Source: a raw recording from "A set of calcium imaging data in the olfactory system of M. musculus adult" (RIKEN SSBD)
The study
In vivo two-photon GCaMP imaging of the adult mouse olfactory system (sensory neuron cell bodies, their axon terminals in glomeruli, and mitral/tufted cells), comparing activity during nasal airflow with activity during odors at several dilutions.

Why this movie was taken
It is one trial of an odor series, not chosen for what it shows. The mouse is alive and tracheotomized, with artificial sniffing (one cycle per 0.6 s, inferred). GCaMP3, brighter when calcium rises, is in mitral/tufted cells of the olfactory bulb; that these are dendrites in glomeruli is inferred. Odor: fenchone, 1:100 (dilution from the file name). Stimulus times are not recorded; onset near 55 s is inferred from sampled trials of the series, and the offset is unknown. Both panels show the same 509 x 509 µm field. Left: fluorescence, fixed contrast. Right: dF/F against the mean of 48-53 s; black no change, red +30%, yellow +80%, white +150% or more, blue -25%, cyan -50%. 88 frames, 0.429 s apart, 39.9 to 77.3 s of an 81 s recording, 3-frame running mean. No motion or bleaching correction; detector offset not subtracted. Sniffs are not resolved; fast flicker or banding may be aliasing.

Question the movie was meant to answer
Does mitral/tufted calcium signal change around the odor presentation, and if so where, when and in which direction?

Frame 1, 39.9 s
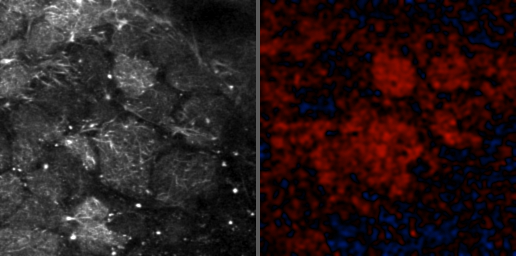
Mitral and tufted cells, the output neurons of the olfactory bulb, each send a primary dendrite into a glomerulus, where it branches into a tuft. Here the tufts probably form the rounded, finely fibrous territories about 50-120 µm across, separated by dimmer gaps where periglomerular cells and glia would be expected. From other work, sensory axons expressing one receptor type converge on each glomerulus and release glutamate onto these tufts, while local interneurons inhibit both the axon terminals and the tufts. Depolarization lets calcium into the dendrites, and GCaMP3 reports it. Some sensory neurons also fire spontaneously or respond to airflow itself, giving each glomerulus its own level of odor-free activity (PMC13116878), so artificial sniffing can drive glomeruli without odor. Fenchone will test whether odor adds to, or suppresses, that ongoing activity.

Some 15 s before the inferred odor onset, the tufts are not at a uniform rest. Calcium signal in the bright glomerulus above the large central one, in its dim neighbor and in the central glomerulus itself stands roughly 10-15% above its 48-53 s level, while other territories lie near that reference. This glomerular patterning suggests airflow-driven or spontaneous activity, although slow focal drift or bleaching could contribute. The resting brightness differences between glomeruli may reflect GCaMP expression or dendrite density as much as calcium.

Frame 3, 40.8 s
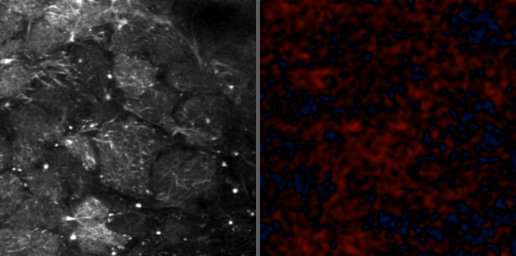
Calcium is falling in the tufts that began above reference, so this early activity is already ending or between bursts, well before the inferred odor onset. The bright glomerulus above the central one loses most of its roughly 15% excess by 40.3 s and no longer stands out from its surroundings at 40.8 s; its neighbor fades too. The large central glomerulus declines more gradually and keeps a weak excess of about 6%, perhaps because its mitral/tufted cells are still receiving some input.

Less depolarization would let pumps and buffers clear dendritic calcium, and GCaMP3 can dim over several hundred milliseconds. The drop is too fast and too glomerulus-specific for bleaching or slow focal drift, which my first note allowed, to be its main cause, and the fine dendrites stay in place. A brief spontaneous burst ending, or sniff-locked calcium sampled at different phases of the 0.6 s cycle, could explain it; one decline cannot separate these.

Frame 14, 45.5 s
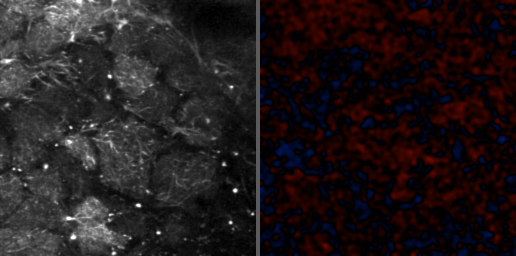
The mitral/tufted tufts stay in a weakly fluctuating baseline, with no sustained response before the inferred odor onset. In the large central glomerulus, calcium still stands about 6-8% above reference at 41.6 s and stands out from its surroundings, then loses most of that excess by 42.5 s. It sits near or slightly below reference at 43.8 s and is weakly positive again, by some 3-5%, at 44.6-45.5 s, so this glomerulus waxes and wanes on a scale of a few percent.

Territories to its left dip slightly at different times, so the changes are not all shared across the field, although many are close to the noise. Small changes in sensory input or inhibition from glomerular interneurons could produce them. With a 0.6 s sniff, aliasing should beat at about 1.5 s and be mostly smoothed out by the running mean, so the slower swing in the central glomerulus is more probably spontaneous. An odor response will need to exceed these fluctuations and persist.

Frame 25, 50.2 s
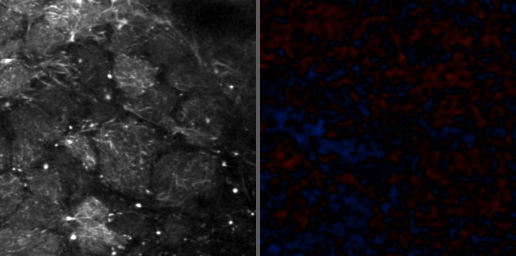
The mitral/tufted tufts continue their weak, unsynchronized baseline activity, and no glomerulus starts a lasting response. The clearest event is in a small, dim territory bordering the large central glomerulus. Its calcium signal is already slightly raised by 45.9 s, stands about 10-15% above reference at 47.2-47.6 s, halves by 48.5 s and is gone by 49.4 s. Because the event is so local and outlasts one 0.6 s sniff, it is probably a spontaneous burst in a few dendrites rather than a shared airflow drive, although fractional changes in such dim tissue are noisy.

The central glomerulus keeps waxing and waning, and the bright glomerulus below it moves by only a few percent, from weakly above reference at 46.3 s to slightly below at 47.2-47.6 s. The shallow dips at 50.2 s may reflect reduced excitation or local inhibition, but are close to noise. The flatter map after 48 s does not show the circuit quieting, because these frames belong to the reference itself.

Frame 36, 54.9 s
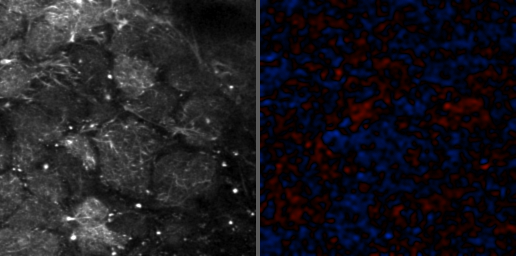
The mitral/tufted tufts reach the inferred odor onset still in weak, unsynchronized activity, with no clear fenchone response. Calcium in the lower-right glomerulus rises by a few percent around 53.2 s and is back near reference by 54.9 s. The glomerulus above it goes the other way, from slightly below reference at 52.8 s to about 5% above in its upper part at 54.9 s. The upper part of the large central glomerulus dips as that happens. Such offset swings fit separate fluctuations in input or local inhibition better than one shared airflow drive.

A small, dim territory at the upper border of the central glomerulus is more persistent, reaching about 10% by 54.1 s and still raised at 54.9 s. It starts too early to credit to odor. Paired gains and losses along nearby fibers suggest slight tissue movement, which could contribute. Only the late rise in the right-hand glomerulus coincides with onset, and it must outlast this background to count as a response.

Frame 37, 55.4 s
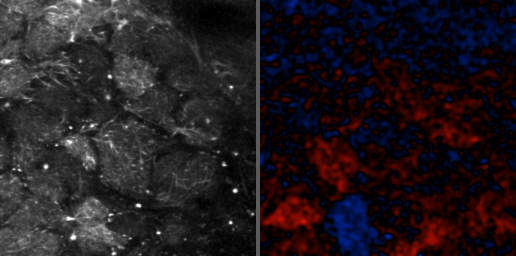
Several glomeruli now change together and in opposite directions, the first pattern that looks like a fenchone response. Calcium rises by roughly 10-15% across the tufts of the lower-left glomerulus and the elongated one beside the large central glomerulus. Dim territory at the lower right also rises. Meanwhile two adjoining glomeruli below the central one, a compact one and its neighbor, both among the brightest at rest, fall by about 10%.

The risers probably receive glutamate from fenchone-sensitive sensory axons. The fall implies that the compact glomerulus had ongoing calcium entry to lose. Inhibition by periglomerular or short-axon cells driven from active glomeruli could remove it, but a drop in sensory drive is at least as likely: in other work, mitral/tufted suppression was nearly always matched by less glutamate in the same glomerulus (PMC8059884). These changes fill whole glomeruli while the fibers stay in place, which argues against movement.

The right-hand rise continues, spreading lower, whereas the patch above the central glomerulus has faded, as background activity would. The running mean blurs timing by about one frame, so which change came first cannot be read, and persistence still needs testing.

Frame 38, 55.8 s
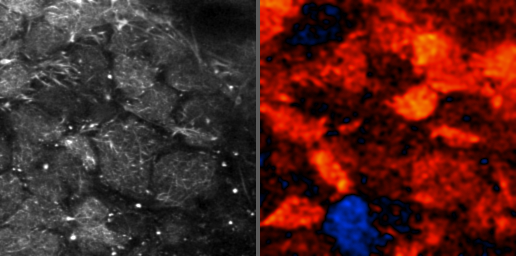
The tufts of many glomeruli now depolarize together, a strong response that fits fenchone arriving. Within one frame, calcium in the round glomerulus above the large central one goes from near reference to roughly 45-50% above it, filling its territory to a sharp edge. Dim territory higher up and at the right margin rises by 40-50%, and the elongated glomerulus reaches about 35%. This exceeds every baseline swing.

The bright glomerulus bordering the round one barely changes, and the large central one rises only weakly, to about 10%. Such selectivity fits receptor-specific sensory input better than a shared airflow surge or movement, although broad weaker gains may include out-of-focus neuropil or lateral excitation.

The compact glomerulus and its neighbor fall further, to about 12-16% below reference, strengthening the case for real suppression. On the right, a narrow fibrous strip climbs to about a third above reference while the glomerulus above it gains less than 10%, so the two belong to differently driven tufts.

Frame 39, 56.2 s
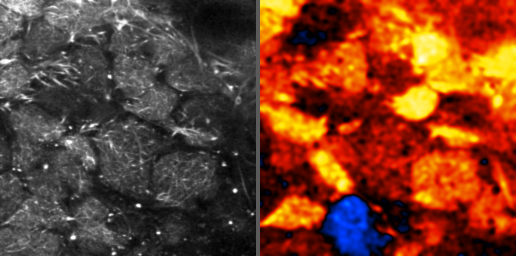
The fenchone response is still building, with calcium roughly doubling its gain in the strongly driven tufts. The round glomerulus climbs from about 50% to nearly 100% above reference, the elongated one reaches about 70%, and the obliquely lying glomerulus to its upper left goes from about 25% to nearly 70%. The large glomerulus adjoining the central one joins more clearly, at about 45%, with its fine dendrites brightening across the territory. Continued glutamate input and indicator lag could both sustain the climb; the running mean also stretches a sharper onset into a ramp.

The large central glomerulus and the bright one bordering the round one reach only about 15-20% above reference, so selectivity persists as excitation grows.

The compact glomerulus drops to about 20-25% below reference, perhaps nearing the limit of the ongoing calcium entry it can lose. The bright upper-left glomerulus is not suppressed as a whole: its small central dip shrinks and its average stands a few percent above reference, from a brief weak excitation or glow from excited neighbors.

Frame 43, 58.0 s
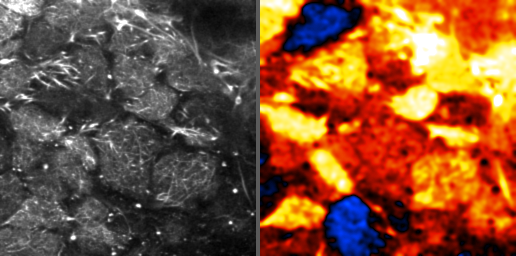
The fenchone response moves from rapid recruitment to a sustained, more contrasted pattern. Calcium in most strongly excited tufts climbs until about 56.7-57.1 s, then levels off. The round glomerulus holds near 120%, and the upper-right territory stays around 150%. The large central glomerulus is recruited too, reaching about 30%. Continued sensory input probably balances calcium clearance and inhibition. The large glomerulus adjoining the central one instead peaks near 60-65% around 56.7 s and then eases slightly, perhaps through adaptation or growing inhibition.

Suppression spreads while excitation plateaus. The bright upper-left glomerulus, weakly raised at first, crosses below reference at about 57 s and averages about 15% below by 58.0 s, with the depressed area spreading outward. The compact glomerulus stays about 20% below throughout. The suppressed territories are the ones brightest at rest, which would fit glomeruli with much ongoing activity to lose, although they may simply hold more indicator. This later fall could reflect slowly building lateral inhibition, a slow drop in sensory drive, or decay of earlier calcium.

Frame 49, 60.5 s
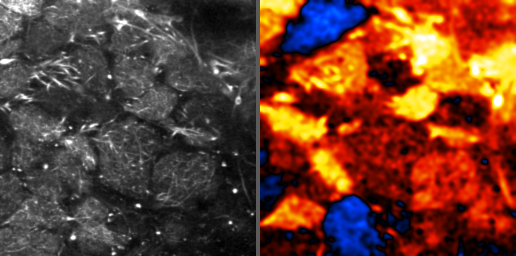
The fenchone response is now adapting in the excited tufts while suppression persists, so the plateau I described was brief. Calcium declines gradually, at different rates: the large glomerulus adjoining the central one falls from roughly 50% to 30% above reference, whereas the round one keeps most of its gain, going from about 120% to 95%. The bright glomerulus bordering it loses most of its weak excess and comes close to reference. Receptor adaptation, transmitter depletion at sensory terminals or growing presynaptic inhibition could each reduce the drive; in other work, habituation to a 30 s odor arose mainly in the sensory neurons themselves (PMC4585128).

The upper-left suppressed glomerulus instead deepens to about 25% below reference and fills out to its borders, while the compact one stays near 20% below. Bleaching would not produce such unequal changes. One small cell body beside a tuft of bright dendrites runs against the adaptation, climbing steadily from about 50% at 58.0 s to 85%, so some cells integrate the odor drive slowly. Odor removal might be expected to let suppressed tufts recover, so fenchone is probably still present, although a falling concentration remains possible. Less glow from surrounding excited neuropil could account for part of the deepening.

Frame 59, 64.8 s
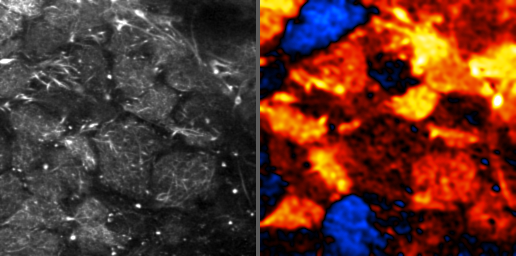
The fenchone response keeps adapting slowly, but one glomerulus breaks the trend with a brief rebound. In the large glomerulus adjoining the central one, calcium rises from about 30% to nearly 40% above reference by 61.4 s, stays up through 62.7 s and returns to about 30% by 63.5 s, so steady adaptation is too simple for it. Because the rise fills this glomerulus and outlasts several sniffs, it is probably a burst shared by its tufts; in other work, gap junctions between tufts couple the mitral cells of one glomerulus (PMC3459005). A lower corner stays brighter afterward, perhaps a few especially active dendrites.

Elsewhere excitation ebbs unequally. The round glomerulus eases to about 80%, while the large central one falls to about 10% and the bright one bordering the round one slips just below reference, so inhibition may now outweigh its weak drive. The slowly recruited cell body instead reaches about 95% by 62 s and holds there. The two suppressed glomeruli stay low without deepening. With no abrupt collective decay or recovery, odor offset is still not evident.

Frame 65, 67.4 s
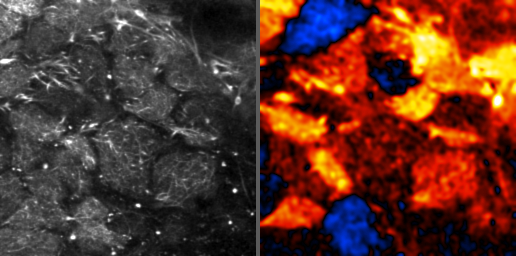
Fenchone's pattern of excitation and suppression holds nearly steady, about 12 s after the inferred onset, so excitation has slowed to a near-plateau after its earlier decline. Calcium in the round glomerulus stays around 75-80% above reference, and the large one adjoining the central glomerulus remains near 30% without another burst. Continued odor-driven glutamate release, balanced by calcium clearance and inhibition, probably sustains these tufts.

Small changes differ between territories. The large central glomerulus stops sinking and regains about 5%, mainly in its upper part, within the range of its baseline swings, while dim tissue at the lower right loses some of its weak gain. Suppression in the compact glomerulus eases from about 20% to 13% below reference after 66.5 s, but the upper-left one stays 20-25% below. Odor removal would be expected to bring a broader decline in the strongly excited tufts, so this easing may be a local fluctuation in inhibition or input, or a first sign that its suppression is lifting.

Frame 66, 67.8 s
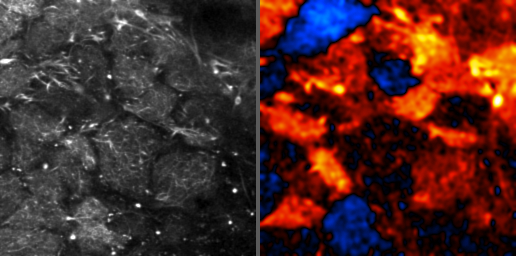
The excited tufts are now losing calcium together, the first broad, abrupt decline since the response began and a good candidate for fenchone leaving. Within one frame the round glomerulus drops from about 75% to 50% above reference, and the large one adjoining the central glomerulus falls by nearly half, to about 17%. The elongated glomerulus dims too, and the large central one returns close to reference. Reduced glutamate release would cut calcium entry while clearance continues; the running mean blurs the exact start.

Suppression does not lift with it everywhere. The upper-left glomerulus deepens slightly and the bright one bordering the round one slips further below reference, whereas the compact glomerulus keeps easing. Inhibition may therefore outlast the excitatory drive, or less surrounding glow may expose it. The unequal losses, with the lower-left glomerulus losing only about a fifth of its gain, argue against uniform dimming. So does one cell body with a long curved process near the upper-left glomerulus, which gains calcium instead, from about 45% to 55%. A shared dip in drive remains possible until the fall proves lasting.

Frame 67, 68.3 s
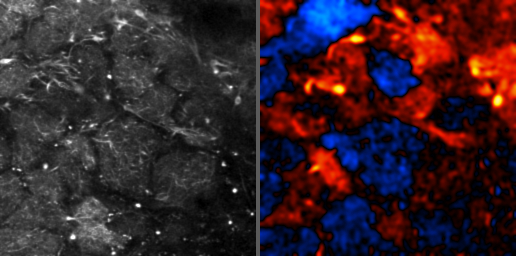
The fenchone response keeps collapsing, so the decline is now more than a one-frame dip and odor removal at about 67-68 s is its likeliest cause. Calcium in the round glomerulus falls from about 50% to 20% above reference, the elongated glomerulus loses about 40% of its gain, and the large one adjoining the central glomerulus is nearly back to reference. The lower-left glomerulus, slower to start, now loses more than half of its remaining gain. As glutamate release fades, pumps probably clear dendritic calcium faster than it enters.

The large central glomerulus goes past its starting level, to about 5-10% below across most of its territory. Inhibition outlasting its weak drive could produce this undershoot, although loss of glow from excited neuropil may contribute.

The upper-left suppressed glomerulus and the bright one bordering the round one stay low or deepen, whereas the compact one keeps easing. Suppression is therefore ending on a different schedule from excitation. Against the general fall, the cell body with the curved process climbs to about 85%. Its steep rise as others drop looks like an OFF response, which a few percent of odor-responsive juxtaglomerular cells show in other work (PMC3578271). The fine dendrites stay in place, which argues against large movement.

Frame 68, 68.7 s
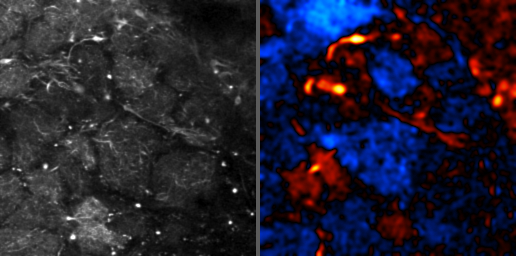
The tufts are nearly back to, and in places below, their pre-odor calcium level, as expected if fenchone drive has stopped, and the loss is still abrupt. The round glomerulus drops from about 20% to nearly reference in a single frame, territory farther up falls to roughly 7%, and the elongated glomerulus loses nearly half its remaining gain.

Undershoot spreads: the large central glomerulus deepens to about 12% below, and dim territories to the right of the bright and round glomeruli go about 5% below reference. Lingering inhibition or post-excitatory hyperpolarization could do this, although lost out-of-focus glow would look similar. The compact glomerulus is almost back to reference, while the upper-left one is at its deepest, about 30% below.

A few structures oppose the fall. The cell body with the curved process rises steeply to nearly 120%, and its process brightens with it. This is a calcium rise rather than slow clearance, and displacement explains it poorly: the surrounding tissue does not shift as the cell lights up, and the same cell does so at this moment in two other fenchone trials. The slowly recruited cell body nearby holds near 100%, and a small star-shaped territory in the lower field, silent during odor, rises to about 10%.

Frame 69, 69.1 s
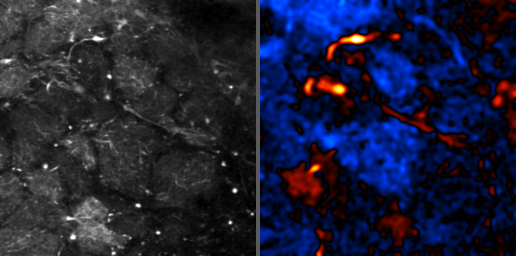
Most fenchone-excited tufts have now lost their excess calcium: the round and lower-left glomeruli sit at or just below reference, and the obliquely lying one, strongly driven during odor, is already about 10% below. A star-shaped territory just above the lower-left glomerulus stands about 15% above reference. It was raised by about 10% during odor as well, so lingering input or continued firing may sustain it. The upper-right territory also falls to reference.

Shallow undershoot spreads into neuropil around the upper-left suppressed glomerulus, and the large central one reaches about 15% below. Meanwhile suppression lifts: the compact glomerulus stays near reference, and the upper-left one becomes shallower for the first time since odor offset, from about 30% to 23% below. Its inhibition may be fading, or its sensory drive returning, though one frame is weak evidence.

The cell body with the curved process reaches about 135%, completing its rise over roughly 1.5 s while surrounding tufts fall. Rising calcium in one cell fits an offset-driven burst, perhaps on release from inhibition, better than slow clearance or displacement.

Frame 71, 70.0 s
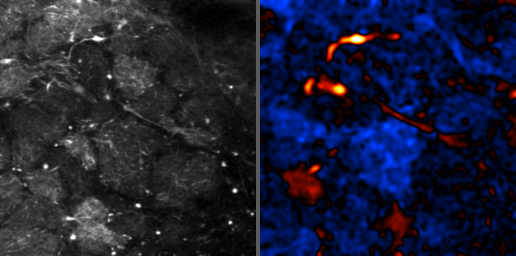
Suppression is now lifting in the tufts that fenchone inhibited, about 2 s after the inferred odor offset, so the circuit is returning to baseline after excitation has largely gone. The bright glomerulus bordering the round one rises from roughly 15% below reference to near it by 70.0 s. The upper-left one also keeps recovering, to about 10% below, which supports the reversal I called weak evidence. Fading interneuron inhibition, or returning airflow-driven input, would let calcium entry resume in these tufts.

The large central glomerulus does not share this recovery: it stays about 15% below reference, and the obliquely lying glomerulus to its left sinks to about 14% below. Both were excited during odor, so their undershoot seems to be a separate, slower process, perhaps post-excitatory hyperpolarization or persistent local inhibition.

The star-shaped territory above the lower-left glomerulus holds about 12-15% above reference, so its cells may still receive input or fire spontaneously. The cell body with the curved process stays near 140%, so its offset response is sustained rather than a brief transient.

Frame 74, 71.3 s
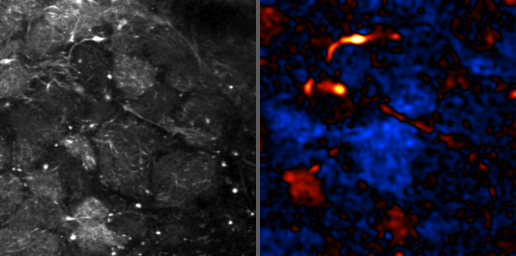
The mitral/tufted tufts are diverging as they settle after fenchone: the deficit deepens in strongly excited glomeruli while other tissue recovers. The round glomerulus, about 5% below reference at 70.0 s, slips to about 12% below by 71.3 s, the elongated one to nearly 10% below, and the large central one stays near 14% below without recovering. Its undershoot has now lasted about 3 s, longer than its baseline dips. Post-excitatory hyperpolarization or slow local inhibition could hold calcium entry below its pre-odor level in these tufts. Dim neuropil to the right meanwhile returns toward reference, and the upper-left corner goes from below reference to weakly above, perhaps as airflow-driven or spontaneous input resumes.

Most of the excitation had already gone, so lost glow, which I offered for the undershoot, explains this later dip poorly. The upper-right fiber strand also regains about half of its lost signal. The cell body with the curved process remains near 140%, and the slowly recruited one near 95%. The star-shaped territory still holds its 15% excess, more like continued activity than slow clearance.

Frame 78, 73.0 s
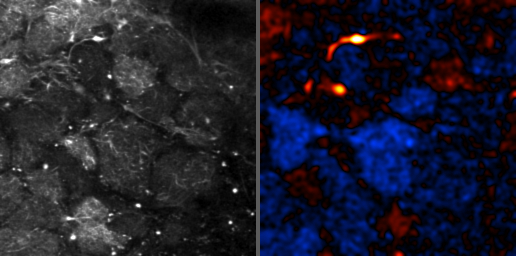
Lingering activity is now subsiding, as the star-shaped territory above the lower-left glomerulus loses the excess it kept after odor offset. Its calcium holds near 15% until about 71.7 s, then falls to roughly 5% above reference by 73.0 s. A plateau followed by a drop fits sustained firing or input that has stopped, with pumps now clearing the calcium. The slowly recruited cell body starts to decline at about the same time, from 95% to 75%, while the one with the curved process stays near 140%, so cells leave the odor at very different rates.

The undershoot outlasts this. The large central glomerulus has stayed about 13% below reference for nearly 5 s, and the territory to its left becomes more evenly depressed. Post-excitatory hyperpolarization or lingering local inhibition could explain both. Two other fenchone trials leave much the same deficits against their own baselines, which makes focal drift an unlikely source.

Activity returns elsewhere: dim territory right of the bright glomerulus, strongly excited by odor, rises to about 10% at 73.0 s, mostly within one frame, and a small patch above the central glomerulus strengthens weakly. These look like spontaneous bursts or a weak rebound rather than renewed odor drive.

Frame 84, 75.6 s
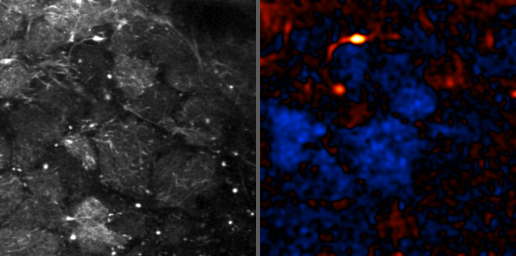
The star-shaped territory above the lower-left glomerulus clears to reference by about 74 s, so that activity has ended, but inhibition or hyperpolarization probably still holds several odor-excited glomeruli below their pre-odor calcium. The round glomerulus shows this clearly, with a deficit of about 11% filling the territory to a sharp border. The large central one and the territory to its left stay similarly low, the central one perhaps slightly shallower.

The large glomerulus adjoining the central one instead drifts back to reference, as does neuropil at the lower left. Such unequal recovery next door makes uniform bleaching a poor explanation.

The rise right of the bright glomerulus lasts over 2 s and, at 10-13%, has not clearly faded, longer than the brief burst I implied. The patch above the central glomerulus fades and returns, fitting spontaneous activity. The slowly recruited cell body loses about 40% of its excess between 73.0 and 75.6 s, as slow calcium clearance or waning firing would produce. The cell body with the curved process stays above 130%, although its thin ends weaken, so its offset-driven activity probably continues.

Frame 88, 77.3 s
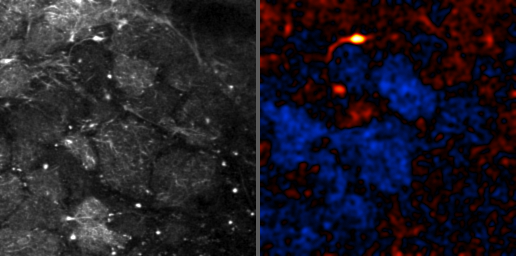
The tufts end the movie in unsynchronized background activity, with several glomeruli still below their pre-odor calcium about 9-10 s after the inferred fenchone offset. The bright glomerulus bordering the round one stays near reference until 76.9 s, then falls roughly 10% below by 77.3 s, merging with the round one's lasting deficit. Because it had recovered by 70.0 s, this new drop is more probably a fresh dip in input or a bout of local inhibition than suppression left over from odor. It is one frame, though, and a weak gain along the upper margin at the same time leaves slight tissue movement possible.

The large central glomerulus eases to about 6% below until 76.9 s, then slips back to 10%, so the recovery I suggested is not established. The rise right of the bright glomerulus fades after 76.4 s, while the patch above the central one strengthens again, as separate spontaneous bursts would. The cell body with the curved process is still near 130%, down only slightly from its peak, while the other slow cell body has fallen to about 35%. The first probably remains active; the second seems to be clearing its calcium.

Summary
Mitral/tufted cells, the bulb's output neurons, receive glutamate from sensory axons in glomeruli while interneurons inhibit them; GCaMP3 reports the resulting calcium. From 39.9 to about 55 s, tufts fluctuated weakly and separately, including a 10-15% glomerular pattern at 39.9 s. From 55.4 s, the compact glomerulus and its neighbor lost calcium as others gained it. Excitation grew until about 57 s, reaching roughly 120% in the round glomerulus and 30% in the large central one, then partly adapted by 64.8 s. Suppression reached 20-25% and spread to an upper-left glomerulus. Excitation collapsed from 67.8 s, probably at odor offset. Suppression lifted at about the same time in the compact glomerulus, by 68.7 s, but deepened first in the upper-left one and lifted there only by about 71 s. Deficits of about 10% remained in the central, oblique and round glomeruli at 77.3 s. One cell body with a curved process lit up at offset and stayed bright.

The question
The movie answers clearly that calcium changed, and in both directions: strong excitation across many glomeruli, moderate excitation in the central one, and suppression in the compact and upper-left ones. After offset, the central, round, oblique and elongated glomeruli, all excited by odor, fell below their starting level. The compact glomerulus also visibly dims in raw fluorescence during odor and recovers by 69.1 s, so its suppression is not only a product of the reference.

Two other fenchone trials of this series repeat the odor map almost exactly and the post-odor map closely, whereas the baseline patterns do not repeat well. The changes are therefore locked to the stimulus, and drift is an unlikely source of the late deficits. Stimulus times remain inferred, and without a no-odor trial any change in airflow at odor switching cannot be separated from fenchone itself. Unresolved sniffs and smoothing hide exact latencies.

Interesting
1. Suppression starts and ends at different times: early onset and early recovery in the compact glomerulus, later in the upper-left one, which is first weakly raised. The suppressed glomeruli are among the brightest at rest. This could mean separate inhibitory routes or loss of ongoing sensory input; in other work, mitral/tufted suppression nearly always came with less glutamate (PMC8059884). I am confident of the timing, not the cause. Imaging glutamate and calcium together, or blocking GABA receptors locally, would test it.

2. The cell body with the curved process rises from about 45% to 135% between 67.4 and 69.1 s, just as tufts collapse, and is still near 130% at 77.3 s. It does the same in the two other trials, without a matching tissue shift, so a true OFF response is likely. Such cells are about 3% of odor-responsive juxtaglomerular neurons in other work (PMC3578271). A star-shaped territory in the lower field, silent during odor, also rises to about 10% at offset. Varying the odor duration would show whether both follow offset.

3. Cells keep very different clocks. A second cell body climbs for about 7 s during odor, holds near 95% until about 72 s and then declines, and a star-shaped territory above the lower-left glomerulus keeps a 10-15% excess until about 72 s. Continued firing seems likelier than slow clearance, because plateaus precede the falls; electrical recording from these cells would test it.

